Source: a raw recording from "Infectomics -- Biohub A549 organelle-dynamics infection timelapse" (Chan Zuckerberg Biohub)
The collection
Live A549 human lung adenocarcinoma cells carrying fluorescent reporters were filmed in 3D over time on Mantis, a combined label-free and light-sheet microscope, with or without virus. With this marker there are 9 uninfected fields (well A1) and 45 dengue fields (MOI 5, five other wells). Nobody chose this recording for what it shows, so it may be uneventful.

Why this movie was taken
It is an uninfected control, with no virus or vehicle added. Left: fluorescence, green = G3BP1 (cytosolic; gathers in stress granules), magenta = pAL40 (viral infection reporter; from general knowledge, flavivirus sensors of this kind are anchored in the endoplasmic reticulum and move into the nucleus once cut by the viral protease). Right: label-free phase of the same field, one plane. 67 frames, 30 min apart, from 5 h to 38 h after the other wells were infected; 0.227 µm per pixel. Fluorescence is a projection that may not span the whole cell depth, shown with gamma 0.7 and fixed contrast; the brightest parts can saturate. No bleaching, drift or focus correction was added. Fields of one well can overlap.

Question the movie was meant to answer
Without virus, how do the distributions of G3BP1 and the infection reporter, and the cells' shape, number and movement, behave over this period?

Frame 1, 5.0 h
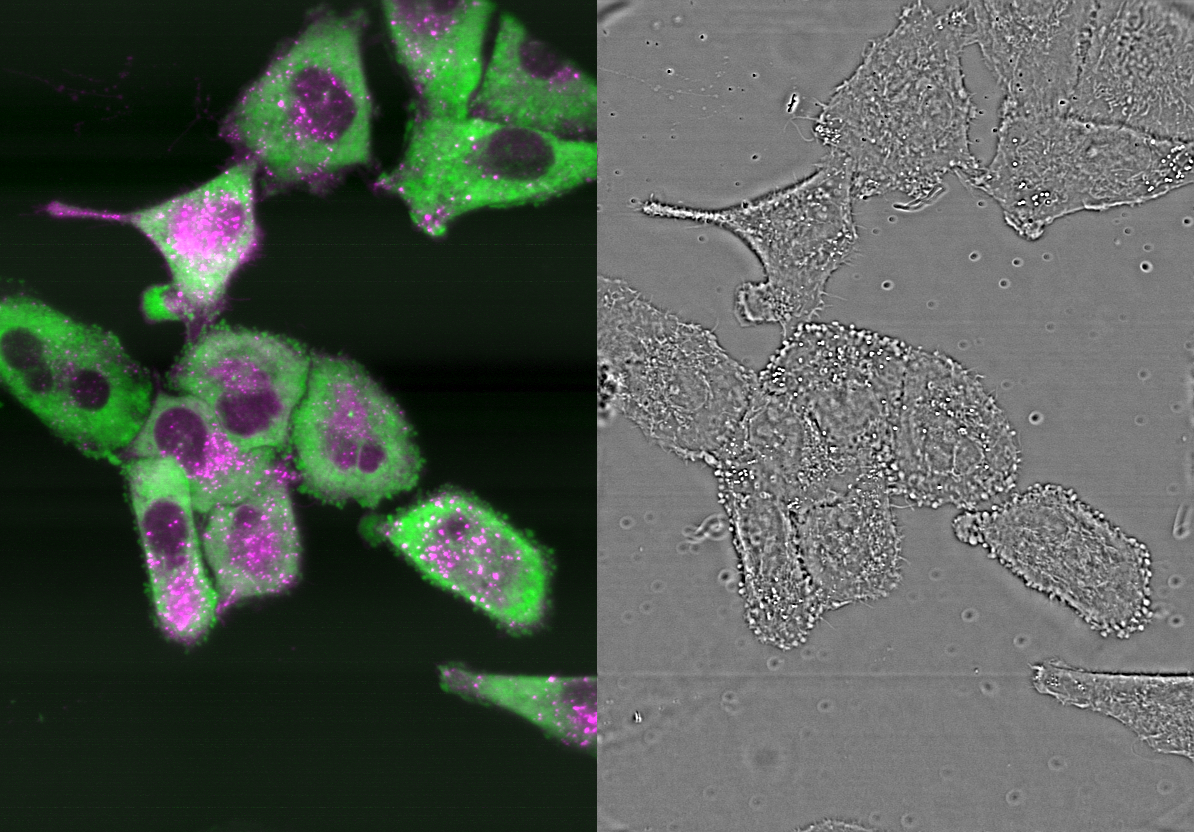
These A549 lung carcinoma cells are in an unstressed baseline state, with G3BP1 still dispersed through the cytosol. G3BP1 is an RNA-binding protein. When translation initiation stalls and mRNAs are released from polysomes, it condenses with them into stress granules. Here it fills the cytoplasm almost evenly and is excluded from the nuclei, with no clear granules, so there is no sign of a translation arrest.

The pAL40 reporter should respond to viral protease, probably by leaving the ER for the nucleus, as a similar ER-anchored dengue sensor does [PMC9640912]. With no virus in this well, any change in it reflects reporter turnover, cell state or background, the baseline against which the dengue wells are read. Two pools are visible. A faint one spreads through the cytoplasm and outlines several nuclei, as expected of protein in the ER and the continuous nuclear envelope. A brighter one forms puncta clustered beside the nuclei; these may be lysosomes digesting the reporter, or aggregates. Most nuclear interiors are dimmer than the cytoplasm around them, so the dim nuclear haze is probably reporter lying above or below. Puncta load varies greatly between neighbours, probably through uneven expression.

The cells form small epithelial islands with open substrate between them. One spindly cell draws out a long, thin process, likely a trailing tail, and several edges are studded with small surface protrusions or blebs. One cell at the island's edge appears binucleate, and another has an unequal, lobed nucleus, both plausible in an aneuploid cancer line.

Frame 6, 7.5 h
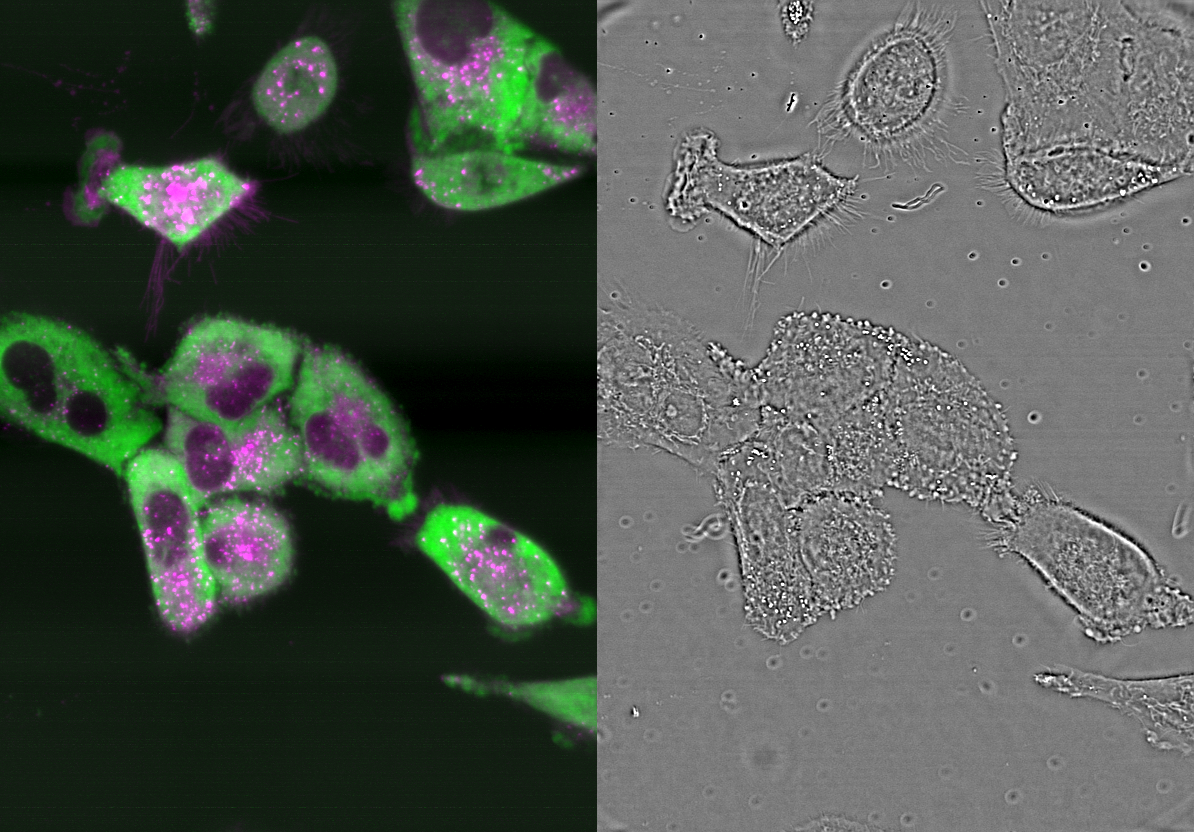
The more isolated cells are repeatedly remodelling their adhesions, while the island holds together. The spindly cell withdraws its thin process within half an hour, forms ruffled lamellae at opposite ends, then elongates, swings round and ruffles again. It gains little ground, so that process was not the settled trailing tail I proposed. The cell beside the island contracts, reaches its neighbour again, then pulls back, leaving retraction fibres that are still anchored to the substrate.

pAL40 signal also marks these fibres and the thin ruffles, where G3BP1 is sparse, so some reporter or membrane-associated background probably reaches the plasma membrane and is not confined to perinuclear puncta.

The upper spread cell holds its shape until 6.5 h, then shrinks to an oval ringed by retraction fibres, and its G3BP1-free nucleus is no longer distinct. Mitotic rounding with nuclear envelope breakdown is likely, but contraction before detachment could look similar; division would settle it. G3BP1 elsewhere stays diffuse, without clear stress granules.

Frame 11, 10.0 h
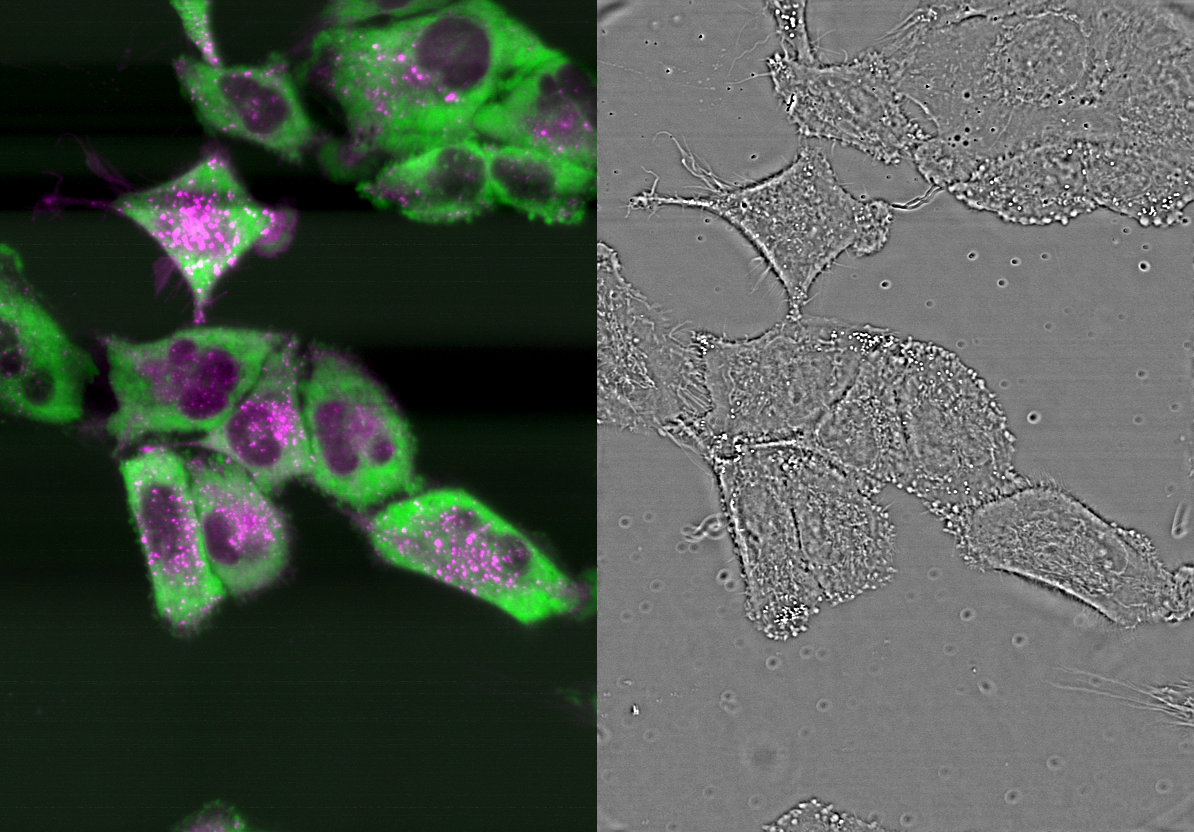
The population is cycling normally: two cells complete mitosis. The oval cell from 7.5 h becomes two daughters by 8.0 h, confirming that its rounding was mitotic. The cell below the large upper-right cell rounds by 8.0 h, with internal bands that are probably condensed chromosomes, and is a pair by 8.5 h. In both, G3BP1 mixes through the body while the envelope is probably open, then is excluded again from the daughters' re-formed nuclei. The daughters respread quickly, so adhesion recovers within about an hour or two. Neither division leaves clear G3BP1 granules; the bright spots in the spindly cell are pAL40 puncta lying in smooth, ungranulated G3BP1.

The island is looser than I suggested. After 9.0 h the binucleate cell pulls away, leaving fibres across the new gap, while the cell on the opposite side regains contact. The spindly cell keeps switching between competing protrusions, ending four-cornered, with little net progress. Its pAL40 stays mainly in puncta, so cell-to-cell variation in reporter load persists without infection.

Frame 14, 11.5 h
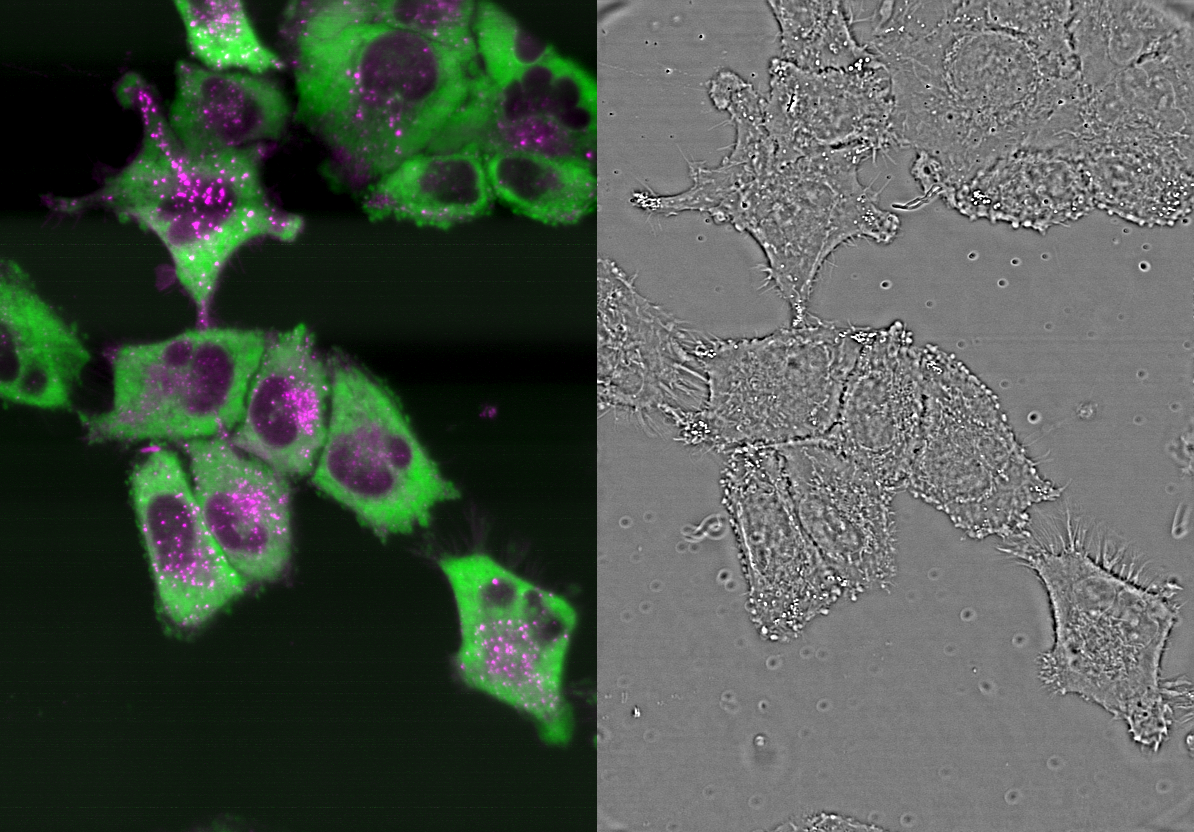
Adhesion to neighbours is reversible in these cells, and the island's outermost cell has now broken away. By 10.5 h its rear lets go of the island cell, leaving retraction fibres on the substrate, while a thin, rounded lamella spreads from its far end toward another cell. Myosin-driven contraction of the rear is probably outpacing turnover of its adhesions. As it flattens by 11.5 h it shows two or three separate G3BP1-free nuclear compartments, so it is probably bi- or multinucleate. The island cell left behind sends two short protrusions into the gap by 10.5 h, which give way to one broader, pointed edge; freed from contact, it probably resumes protrusion. The rest of the island stays together.

The spindly cell drops its link to the island, restores it by 11.0 h, and flattens against the cell above. By 11.5 h pAL40 puncta form a file along its new upward arm, as expected of vesicles carried on microtubules, which favours vesicles over static aggregates. As it spreads, its G3BP1 looks dimmer and its nucleus clearer, probably because it is thinner. No clear stress granules form, and the re-formed nuclei of the paired daughters still exclude G3BP1.

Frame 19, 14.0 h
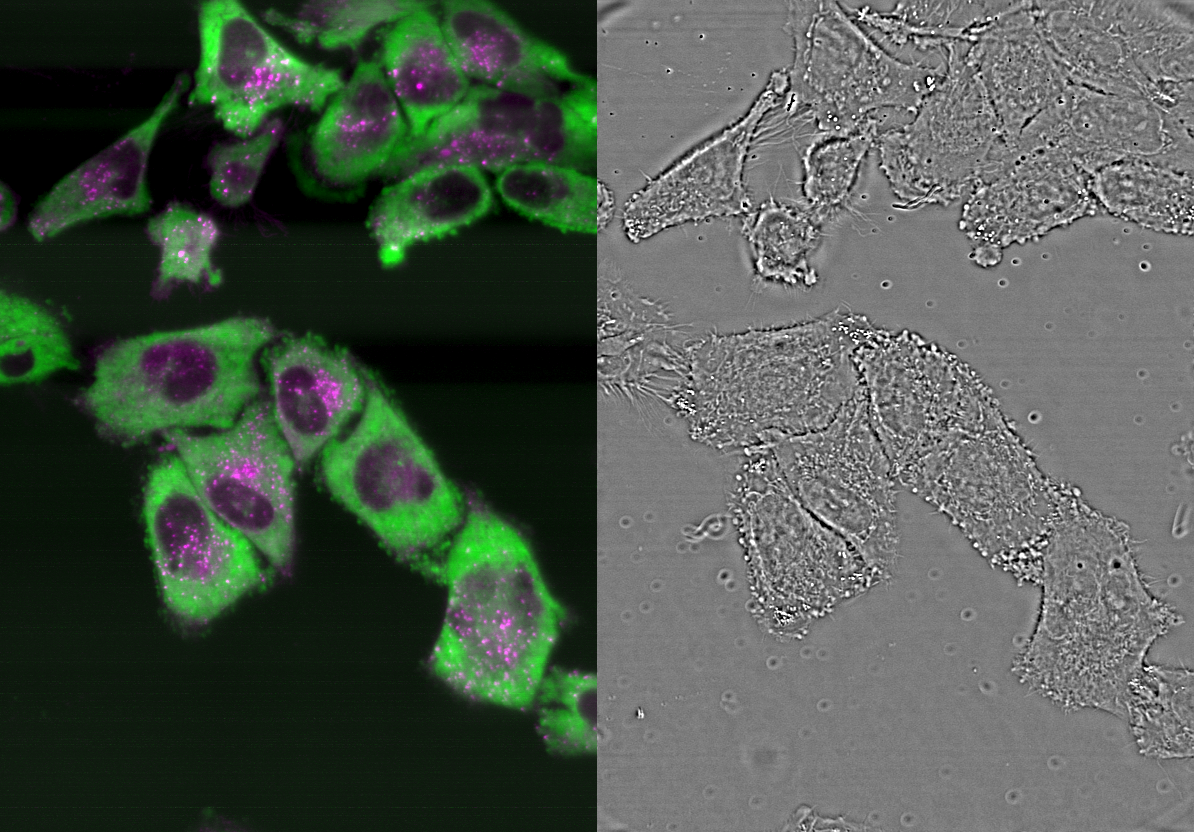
Two more cells divide, confirming that the culture is still proliferating. The spindly cell drops its island link by 12.0 h and stretches obliquely while the cell above it elongates and moves off. At 13.5 h it is a sphere tethered by pAL40-marked retraction fibres, and by 14.0 h two small cells lie along the main fibre axis, which is also the axis it had stretched along at 13.0 h. In other cultured cells both retraction fibres and the interphase long axis can guide the spindle [PMC7521479]; here the two cues coincide, so either could have set this division axis. The daughters look unequal, but spreading and focal depth could exaggerate that. pAL40 puncta appear in both, so they pass to progeny.

The large upper-right cell is furrowed at 13.5 h and two respreading cells by 14.0 h, their nuclei again excluding G3BP1.

The cell I described as broken away touches the island again by 14.0 h, so that separation was temporary. One upper-right cell swells a G3BP1-filled bulge, probably a cytoplasmic bleb. Elsewhere G3BP1 stays diffuse, and no clear stress granules form.

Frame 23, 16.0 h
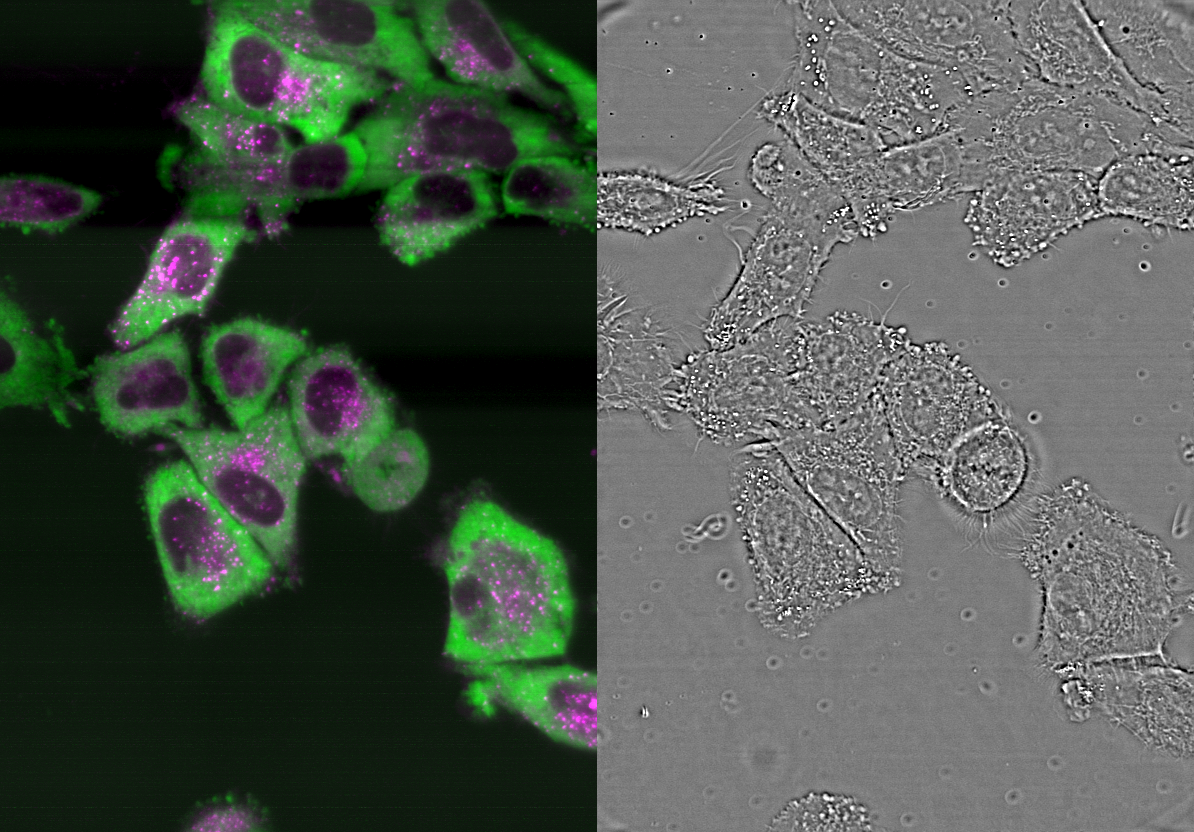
Division continues inside the lower island, and the tissue opens and reseals around it. The spread cell at its upper edge rounds by 14.5 h, its nuclear space now filled with G3BP1 except for a small patch, probably condensed chromosomes. It is waisted at 15.0 h, and two daughters with G3BP1-excluding nuclei stand by 15.5 h, already touching their neighbours. The cell beside the island's right side then rounds between 15.5 and 16.0 h, ringed by retraction fibres; a dark internal band suggests a metaphase plate. Its withdrawal breaks contact with the cell below. Both mitotic cells show dimmer G3BP1, perhaps partly because rounded cells extend beyond the imaged depth.

The spindly cell's daughters respread: one joins the upper group, while the other bridges to the lower island. The bridging daughter carries more bright pAL40 puncta, suggesting unequal inheritance. These sit beside the nucleus at 14.5 h, then spread along the elongating cell. The bulge is gone by 14.5 h, fitting a reversible bleb. No clear stress granules form.

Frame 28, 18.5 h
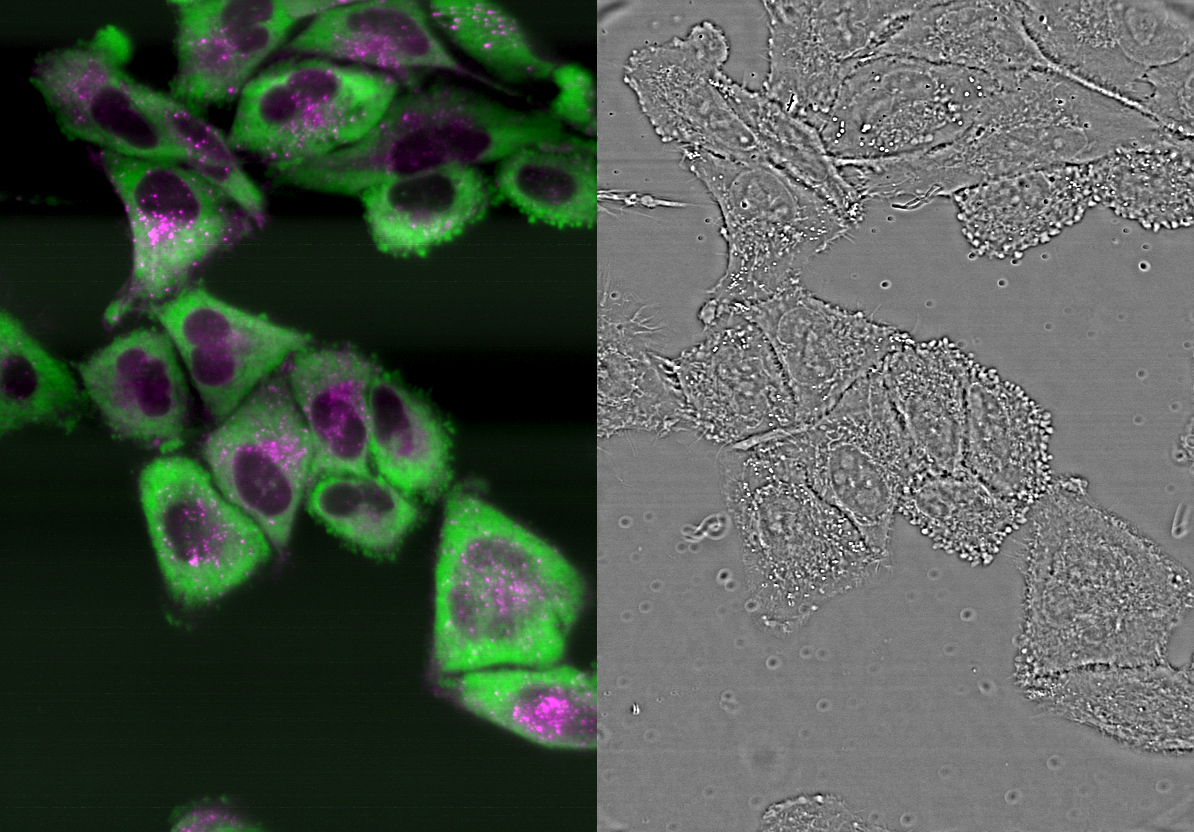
The rounded cell beside the lower island completes mitosis, which supports the metaphase reading. At 16.5 h its surface blebs vigorously, probably as cortical contraction pushes cytoplasm out through weak membrane-cortex links around cytokinesis. By 17.0 h two daughters lie side by side, with G3BP1 being excluded from their re-forming nuclei. They flatten against their neighbours by 17.5 h, and the large cell alongside reaches them, narrowing the gap. Small blebs or protrusions persist mainly along their free edge.

In the bridging spindle-cell daughter, pAL40 puncta gather at one side of the nucleus by 17.0 h and stay there as the cell broadens. This probably reflects vesicles collecting near the microtubule-organizing centre, and the nucleus does not fill with reporter. Above it, one cell advances behind a broad lamella while a slender neighbour aligns alongside. The cell at the opposite free edge moves out of view, leaving a thin trailing process. G3BP1 remains diffuse, so neither division nor migration induces clear stress granules.

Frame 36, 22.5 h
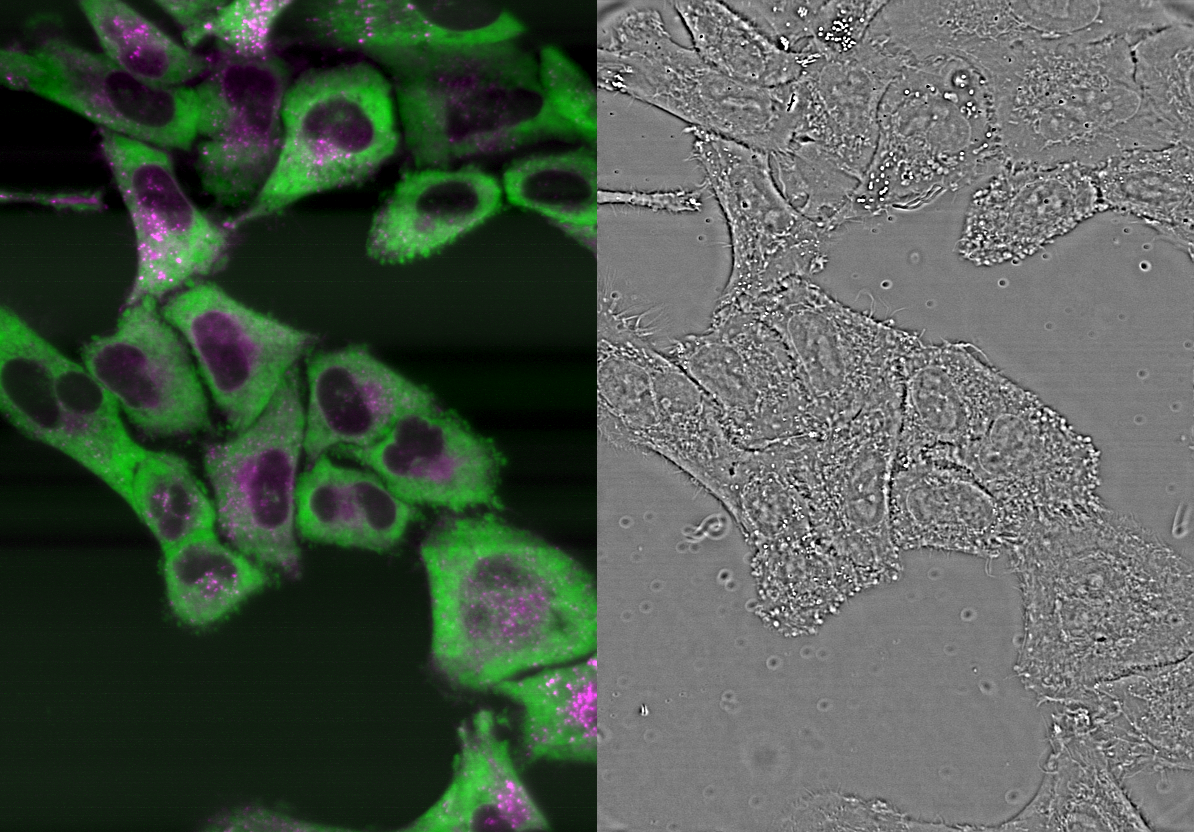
The lower island completes another division while its neighbours move into the space it frees. The spread cell at its lower edge pulls inward by 20.0 h, leaving retraction fibres, and its G3BP1-free nucleus disappears. It is rounder at 21.0 h and divided by 22.0 h, and the daughters already adhere again with G3BP1-excluding nuclei. During rounding a cell from the far side advances along the vacated edge and meets a daughter. It appears binucleate, so it may be the binucleate cell that pulled away earlier.

The slender upper cell extends past the bridging spindle-cell daughter at 19.0 h, then withdraws. A different upper cell draws out a tapered arm that reaches the daughter by 21.0 h. The daughter's pAL40 puncta leave their perinuclear cluster for its lower arm, again fitting microtubule-borne vesicles.

Several neighbours have indented nuclei, with hazy pAL40 signal beside the notch, perhaps where the centrosome and endomembranes press in. G3BP1 still forms no clear stress granules.

